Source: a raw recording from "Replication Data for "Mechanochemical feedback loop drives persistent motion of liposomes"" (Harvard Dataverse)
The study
A cell-free system with no living cells. Purified E. coli MinD, an ATPase that binds membranes with ATP, and MinE, which stimulates its ATP hydrolysis and release, are combined with cell-sized liposomes on a negatively charged supported lipid bilayer and imaged by confocal microscopy. Recordings vary buffer salts, lipid phase separation and the position of MinE's tag.

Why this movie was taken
It belongs to the phase-separated set (DOPC/DOPG/DSPC/cholesterol liposomes), with MinE-His, 0 mM MgCl2 and 150 mM KCl (buffer inferred from the run number). It is one of several crops of run 3739. Columns, left to right: mCherry-MinD (magenta), Atto488-MinE (green), Atto655-PE lipid (grey). The lipid dye is in bilayer and liposomes and labels the disordered phase, so ordered domains are dark. Rows, from one z-stack per frame (0.65 µm steps): top, bilayer level from above (mean of 2-3 planes); middle, maximum projection from above of planes from about 2 µm higher; bottom, x-z maximum projection, bilayer side down. 84 frames, 170 s apart, 0 to 235.8 min; 0.078 µm/pixel. Time of protein addition is unknown. Projections merge depths; faster changes are missed. Lightly smoothed; each panel has its own fixed contrast, so brightness cannot be compared between panels; brightest objects clip.

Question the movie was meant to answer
How, if at all, do the liposomes' position, shape and lipid pattern change over time, and where are MinD and MinE on liposomes and bilayer meanwhile?

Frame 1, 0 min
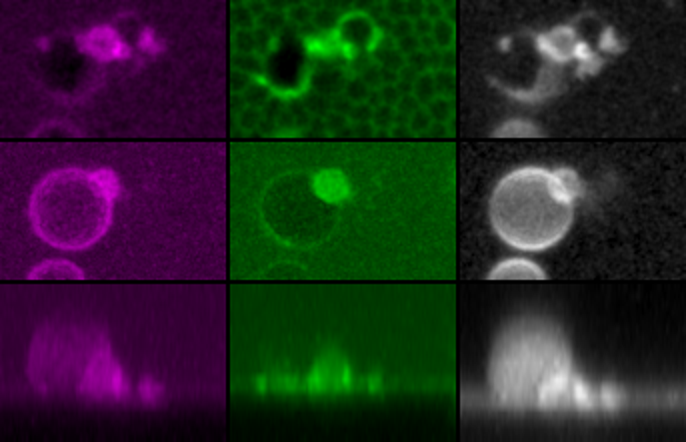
This is a stripped-down form of the system that positions division in *E. coli*. MinD with bound ATP dimerises and anchors to negatively charged membrane. MinE binds it there, stimulates hydrolysis and releases it, and MinD rebinds after nucleotide exchange. Coupled to diffusion, this cycle is known to produce waves or, with MinE-His at higher MinD:MinE ratios, stationary labyrinths and spots (PMC8155659). The experiment asks whether such patterns act on liposomes resting on the same bilayer, and whether ordered and disordered lipid domains respond.

The proteins have already self-organised: MinE forms a mesh of bright borders around low-MinE patches on the bilayer, and MinD is faintly the inverse, about a tenth weaker along those borders. One frame cannot show whether the mesh moves or turns over. A large, round liposome, about 6 µm across, sits among small vesicles, with a second at the field edge. MinD coats the large liposome's upper membrane, where MinE is faint. At its base, both proteins are depleted from the footprint, and MinE gathers along part of the edge. The lipid dye is also dark there beside a disordered crescent, so an ordered domain probably faces the bilayer, although a gap above it could look similar. The upper membrane shows no obvious dark domain. The adjoining small vesicles are rich in MinD and MinE; one looks filled with MinE, but projection cannot separate lumen from surface.

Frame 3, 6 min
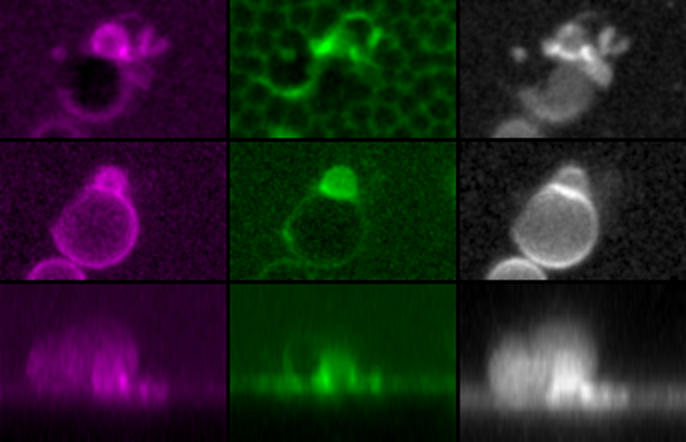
The large liposome is moving and changing shape. It shifts by about 2.3 µm, roughly two-fifths of its diameter, more in the second half of the interval, until it meets the second liposome and presses against the small MinE-rich vesicle, where they share a flat border. The MinE arc at its base lay beside the direction of travel at the start and hardly moves; the liposome slides past it, so the arc ends up on the trailing side. That side is drawn into a blunt corner, and MinE is now locally enriched there and rises along the wall. The corner suggests an adhesion to the bilayer that resists or steers movement. Uneven Min-controlled adhesion could contribute to the shift, but the arc did not start at the rear, and vesicle contacts or drift are alternatives.

The MinD-poor footprint moves with the liposome, but the lipid-dark area largely stays behind. Disordered membrane now fills most of the base, so MinD depletion there is not simply due to an ordered domain. The first note's ordered-domain reading is weaker: rotation or tilt could also change what faces down. MinE's mesh has rearranged into somewhat larger compartments and extends into part of the vacated area, so it is not a fixed scaffold.

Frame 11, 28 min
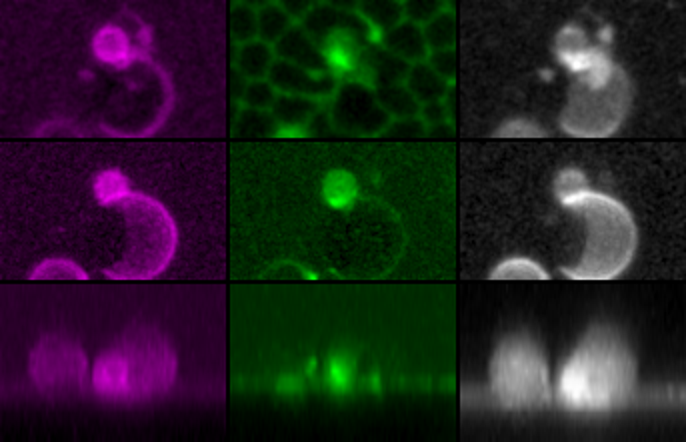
The large liposome loosens its grip on the bilayer, then apparently rolls. Until about 26 min it creeps slowly while its MinD-depleted footprint shrinks almost to nothing; it also rounds up, losing its blunt corner, and stands taller over a narrower base, suggesting peeling and lift-off. MinE persists as a streak up the corner side until this stage. By 28 min the liposome has jumped about a third of its diameter, separated from the second liposome, and settled with a broad disordered base.

A large lipid-dark region now occupies its trailing flank and upper surface. Rolling in the direction of travel would bring an ordered domain up from the lower trailing side, so the 6 min doubt about that domain now looks too strong. MinD is missing from the same region, as expected if anionic DOPG and MinD favour the disordered phase. Loss of Min-dependent adhesion may have permitted release, though passive drift could have turned it. Meanwhile, the bilayer's MinE mesh coarsens into fewer, larger compartments.

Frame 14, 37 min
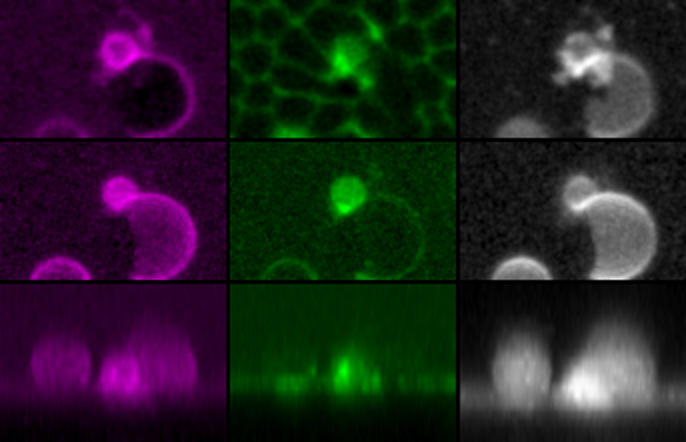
The large liposome keeps moving the same way by about a quarter of its diameter, with the longest step before 31 min, and its contact with the bilayer matures. The disordered base is already broad at 28 min and does not enlarge, yet MinD beneath it falls from roughly the bilayer's own level to far below it, mostly by 34 min. The MinD-depleted footprint is therefore not made by spreading; the gap probably tightens, squeezing or gradually clearing MinD out over several minutes after touchdown. The second liposome barely moves, which argues against uniform drift, although it may simply be held more firmly. The small MinE-rich vesicle and a lipid fragment beside it follow, suggesting they are tethered.

The ordered domain partly retreats on the upper face, from about a third to under a quarter of the visible disc and mostly by 31 min, while a dark notch opens in the trailing base by 34 min. Forward rolling would carry it upward, so the 28 min rolling account does not explain this step; sliding with slight back-rotation, or domain drift, fits better. MinD is depleted under both phases. MinE's mesh re-forms in the vacated area and fades under the new footprint. Differential adhesion could therefore pull the liposome, but no clear MinE arc marks the trailing edge.

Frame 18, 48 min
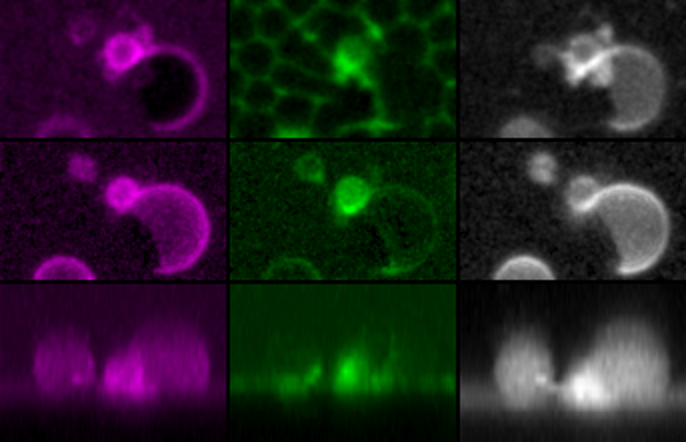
The large liposome now appears to swing around its small, MinE-rich neighbour. It moves about another fifth of its diameter, in small steps, away from the second liposome, while the small vesicle barely shifts and stays in contact. The ordered domain's boundary turns by about 20° in the same sense, so the vesicle probably acts as a pivot.

The domain's base notch opens fully by 43–45 min and joins the lipid-dark trailing flank, as expected if the body also tilts slightly; the disordered share of the upper face stays nearly constant.

MinE again borders the trailing side, as a line near the disordered base's edge and a bright spot at its far corner, with the strongest signal by 48 min. MinD remains depleted under the base. This revives uneven adhesion as a candidate drive, but MinE could simply be gathering at an edge formed by the motion. A separate MinD- and MinE-bearing vesicle appears only at 48 min, probably arriving from solution.

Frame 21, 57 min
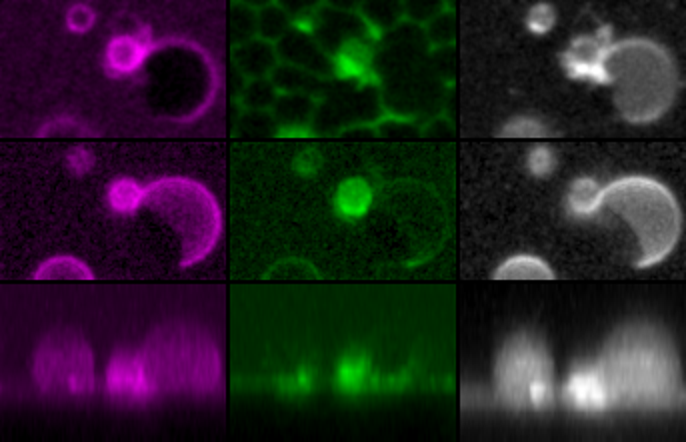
The large liposome keeps swinging around the small MinE-rich vesicle in small steps, about a sixth of its diameter in all, but it now also appears to roll in the direction of travel. Disordered membrane fills the trailing part of the base, making the footprint rounder, while the ordered domain takes a larger share of the upper face and its far edge sweeps forward. Both changes fit trailing membrane turning upward. They reverse the tilt seen by 48 min although travel continues, so rolling is probably not tightly coupled to movement; domain drift within the membrane could contribute.

MinE still lines the lower trailing edge, but its wall streak and far-corner spot weaken after 51 min without halting the liposome, so that accumulation is not clearly the drive. MinD stays depleted beneath the whole base.

The newly arrived vesicle settles on the bilayer by 51 min: its MinD- and lipid-rich outline sharpens at bilayer level and then hardly moves, suggesting that it adheres.

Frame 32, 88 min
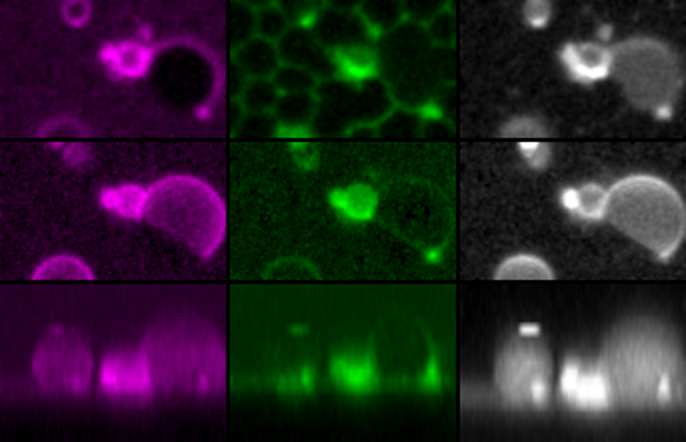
The large liposome nearly stalls as a translating body, shifting by less than a tenth of its diameter, almost all of it before about 65 min, but its ordered domain keeps turning. On the upper face, the domain's curved boundary straightens and retreats, mostly by 74–77 min, and its far end swings forward around the small MinE-rich vesicle. Disordered membrane gains area above while the trailing edge of the base draws in, so the ordered domain now faces more sideways. Slight back-roll explains this better than the forward roll proposed at 57 min.

MinE climbs the far trailing wall again by 63–68 min without faster travel, further weakening the case for it as the drive. A small vesicle carrying MinD, MinE and lipid then appears on the liposome: on its leading rim at 71 min, high on its upper face at 74 min (several spots, possibly one moving vesicle caught repeatedly), and at the trailing end of the domain boundary at 77 min, where it stays and sinks to the base by 80–82 min. This looks like one vesicle wandering over the membrane until captured, though separate arrivals are possible. Another joins the pivot vesicle at 85 min. Capture at contacts suggests adhesion, perhaps Min-assisted. The bilayer mesh rearranges only slowly.

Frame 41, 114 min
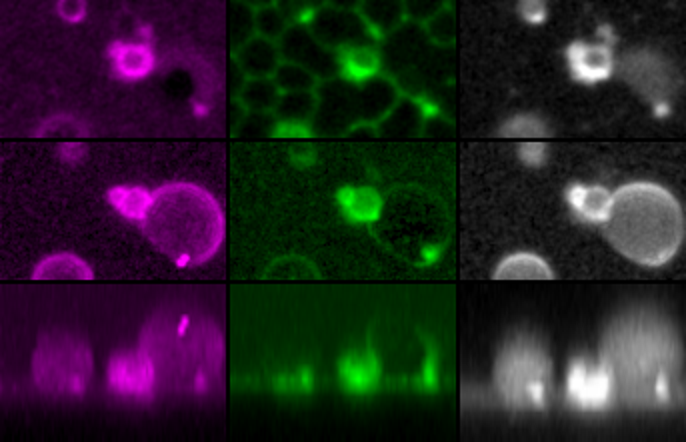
The large liposome is losing its grip on the bilayer again while turning over almost in place. Its MinD-depleted footprint shrinks steadily, to about a third of its area, leaving a patch near the trailing edge. On the leading side MinD returns to above the bilayer's level although the disordered base there is not dimmer, so the depletion reverses, probably because opening the gap lets MinD reach the membrane. The body also grows taller, which fits peeling and lift from the leading side. The trailing part of the base, by contrast, loses disordered lipid while MinD stays low.

On the upper face, disordered membrane expands from about four-fifths of the disc to nearly all of it, mostly by 105 min, supporting continued back-roll that carries the ordered domain down the trailing side and perhaps under it. Rounding or domain drift may contribute. MinE extends up the walls as the footprint shrinks, as it did before the 28 min jump, but whether it drives release remains unclear.

The small vesicle at the base stays put, probably adherent. A particle bright only for MinD appears on the liposome at 114 min, possibly a passing aggregate.

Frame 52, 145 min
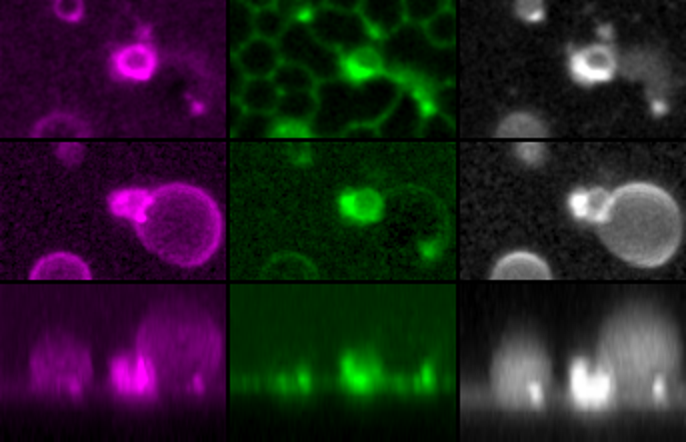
The large liposome has nearly finished detaching from the bilayer, yet it stays put. Its MinD-depleted footprint dwindles to a faint trace by 145 min. Around that trace the base goes lipid-dark, mostly by 131 min, leaving the disordered base as a narrow band on the leading side. The last contact may therefore be made by the ordered domain that back-roll carried down, although lifting of the trailing flank would look similar. MinE fills this zone, thickening by about 131 min into a strip from the pivot vesicle to the small adherent vesicle. MinE probably enters the widening gap and binds MinD there, possibly on both facing membranes, though MinD shows no comparable strip.

Detachment at 28 min preceded a jump; here the liposome and the second liposome shift by only about 0.2 µm. The bilayer's MinE mesh does not shift with them, so this is slow creep rather than field drift. The two small vesicles may tether the large one. MinE's wall streaks shorten early while the footprint keeps shrinking, so wall MinE is not needed for continued release.

The MinD-only particle crosses the liposome by 119 min and disappears by 125 min, when a lasting MinD spot appears at the pivot contact. The particle may have been captured there rather than just passing, as suggested at 114 min.

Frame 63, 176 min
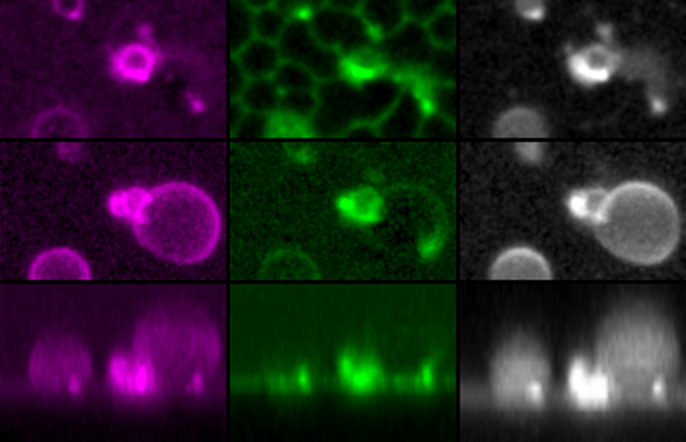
The system has settled into a near-steady state. The large liposome stays tethered between the pivot vesicle and the small adherent vesicle, moving by only a few percent of its diameter. Its residual MinD-depleted patch, dim disordered base and MinE strip all persist to 176 min, so the detachment that looked nearly finished at 145 min has stalled. The remaining contact, the two vesicles or both probably hold it. A MinE-rich strip lasting this long suggests a maintained binding zone rather than a passing wave, though molecules could still be exchanging within it.

MinE extends modestly up the far trailing wall by 176 min without visible movement, so wall MinE alone does not propel the liposome. Beneath the second liposome, MinE spreads into a broader patch as that liposome creeps slightly farther into the field; its base could be peeling or simply coming into view. The bilayer's MinE compartments barely rearrange, consistent with a quasi-stationary Min pattern. A MinD-bright particle seen above the large liposome only at 156 min leaves no lasting trace.

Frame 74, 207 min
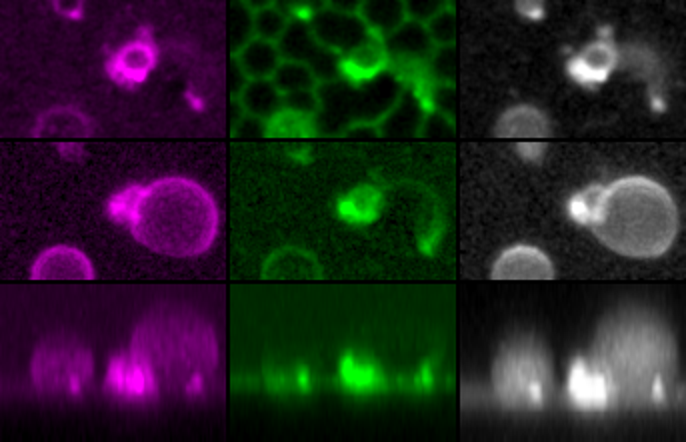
The large liposome remains tethered, but the near-steady state is not completely static. It leans or creeps toward the pivot vesicle by less than a tenth of its diameter and overlaps it more from above, while the small adherent vesicle stays nearly put. The second liposome shifts slightly along the bilayer in the opposite sense and the MinE mesh does not shift at all, so uniform field drift cannot explain the movement; slow relaxation of the contacts is a likelier cause.

The large liposome's residual MinD-depleted patch shows no clear further shrinkage, which supports the stalled release suggested at 176 min, although its MinE strip broadens near the pivot, so the contact is still rearranging. MinE also reaches higher along the far wall by 202–207 min, again without a jump.

Beneath the second liposome, MinE still fills the base, with MinD mainly at its rim, so a MinE-rich contact zone can persist without marked movement. The surrounding MinE mesh keeps nearly the same compartments, supporting a quasi-stationary pattern, although these images cannot show molecular turnover within it.

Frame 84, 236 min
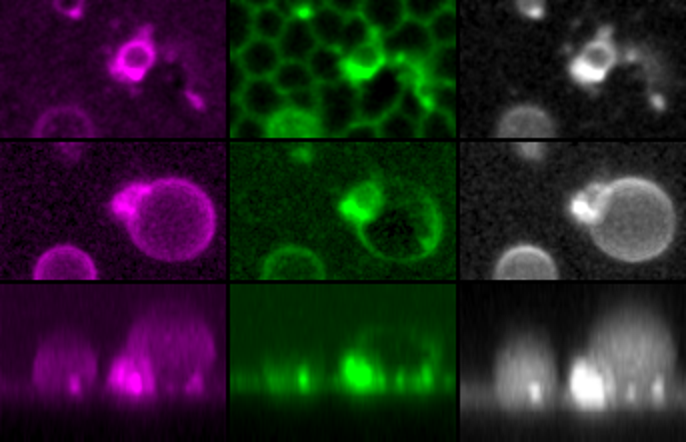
MinE spreads around the large liposome, breaking the pattern that had kept it mostly at the base and on one wall. Its rim is faint at 216–219 min, nearly complete in the next frame at 222 min and still present at 236 min. The side view shows MinE rising over the body, so a focus shift alone is unlikely, although the second liposome's rim also strengthens slightly. MinD already coats this membrane, so MinE is probably joining existing MinD, perhaps as slow release or reorientation changes access or the local MinE:MinD balance. MinE remains dark inside the rim, consistent with little entering the lumen.

The liposome rounds up and shifts by less than a tenth of its diameter, still tethered, so even an encircling MinE coat causes no jump. Its disordered base fades further while the MinE strip breaks up into spots, and a small lipid-bright spot, possibly another vesicle or membrane remnant, emerges beneath it from about 213 min. The MinD-depleted patch persists, fluctuating without a clear trend, so the last contact neither opens nor regrows. A new MinE border divides a large bilayer compartment, showing that the near-stationary mesh can still remodel.

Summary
MinD with ATP binds anionic membrane; MinE binds it there and triggers release. From other work, this cycle plus diffusion makes patterns, including stationary ones with MinE-His (PMC8155659). Here MinE forms a bilayer mesh that coarsens mostly within the first 10–20 min, then remodels slowly; MinD is at most its faint inverse, weaker along MinE borders, and turnover is not resolved.

The large liposome shifts by 6 min, loosens by 26 min, jumps by 28 min onto a broad base, and MinD clears from beneath it by about 34–37 min. It swings around a small MinE-rich vesicle until 57 min, then nearly stalls while its ordered domain turns out of view from above by about 105–114 min. From 88 to 145 min its MinD-depleted footprint shrinks to a trace, probably as the leading base peels off; the last patch becomes lipid-dark, perhaps because the ordered domain turns under it. It stays there, probably tethered by small vesicles, while a MinE strip occupies the former contact. MinE encircles it from about 222 min. Adhesion probably governs its mobility; whether Min proteins drive the movement remains a guess.

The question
Partly answered. The large liposome moves by about 8 µm, more than its diameter, mostly before 57 min (0, 37, 88 min), whereas the second hardly moves and the mesh shows no stage drift after about 30 min. It changes from a broad-based body to a taller, rounder one (88, 145, 236 min). Its ordered domain changes position, probably by rotation, though domain drift is possible. MinD coats the upper disordered membrane, is sparse on the ordered domain (37, 88 min) and is depleted beneath broad contacts. MinE occupies the bilayer mesh, small vesicles and contact edges, later the old contact and rim (145, 236 min). Cause is not answered: MinE accumulation does not consistently accompany movement, the first MinE arc did not start at the rear (0, 6 min), and there is no Min-free or ATP-free comparison here.

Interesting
MinD is depleted beneath the base even where it is disordered (37, 88 min). The depletion develops over about 6–9 min after the base has already become broad (28–37 min), and reverses on the leading side while disordered lipid is still there (114 min). Tight contact may exclude MinD. Confidence is high for the pattern, moderate for the cause. Interference reflection imaging of the gap, plus an inert membrane-bound protein, would test this. From other work, KCl promotes adhesion between lipid membranes (PMC7986748), so contact need not depend on Min proteins.

MinE enriches in weakened contacts without matching MinD enrichment: the strip under the large liposome (145 min) and the second liposome's base (236 min). The mesh borders are also slightly MinD-poor, so the strip may be a thickened version of them. MinE may stay on lipid after MinD leaves, as some models assume (PMC3854456), bridge membranes, or cycle rapidly with sparse MinD. Confidence is moderate for enrichment, low for bridging. Compare MinE lacking its membrane-targeting sequence, omit MinD, and use FRAP.

MinE encircles the MinD-coated liposome only late (222–236 min), within one frame interval and without a jump. Local MinE:MinD balance, nucleotide state or access may have shifted. Confidence is moderate that the rim is real, low on cause. Faster imaging, ATP regeneration and MinE titration would help.

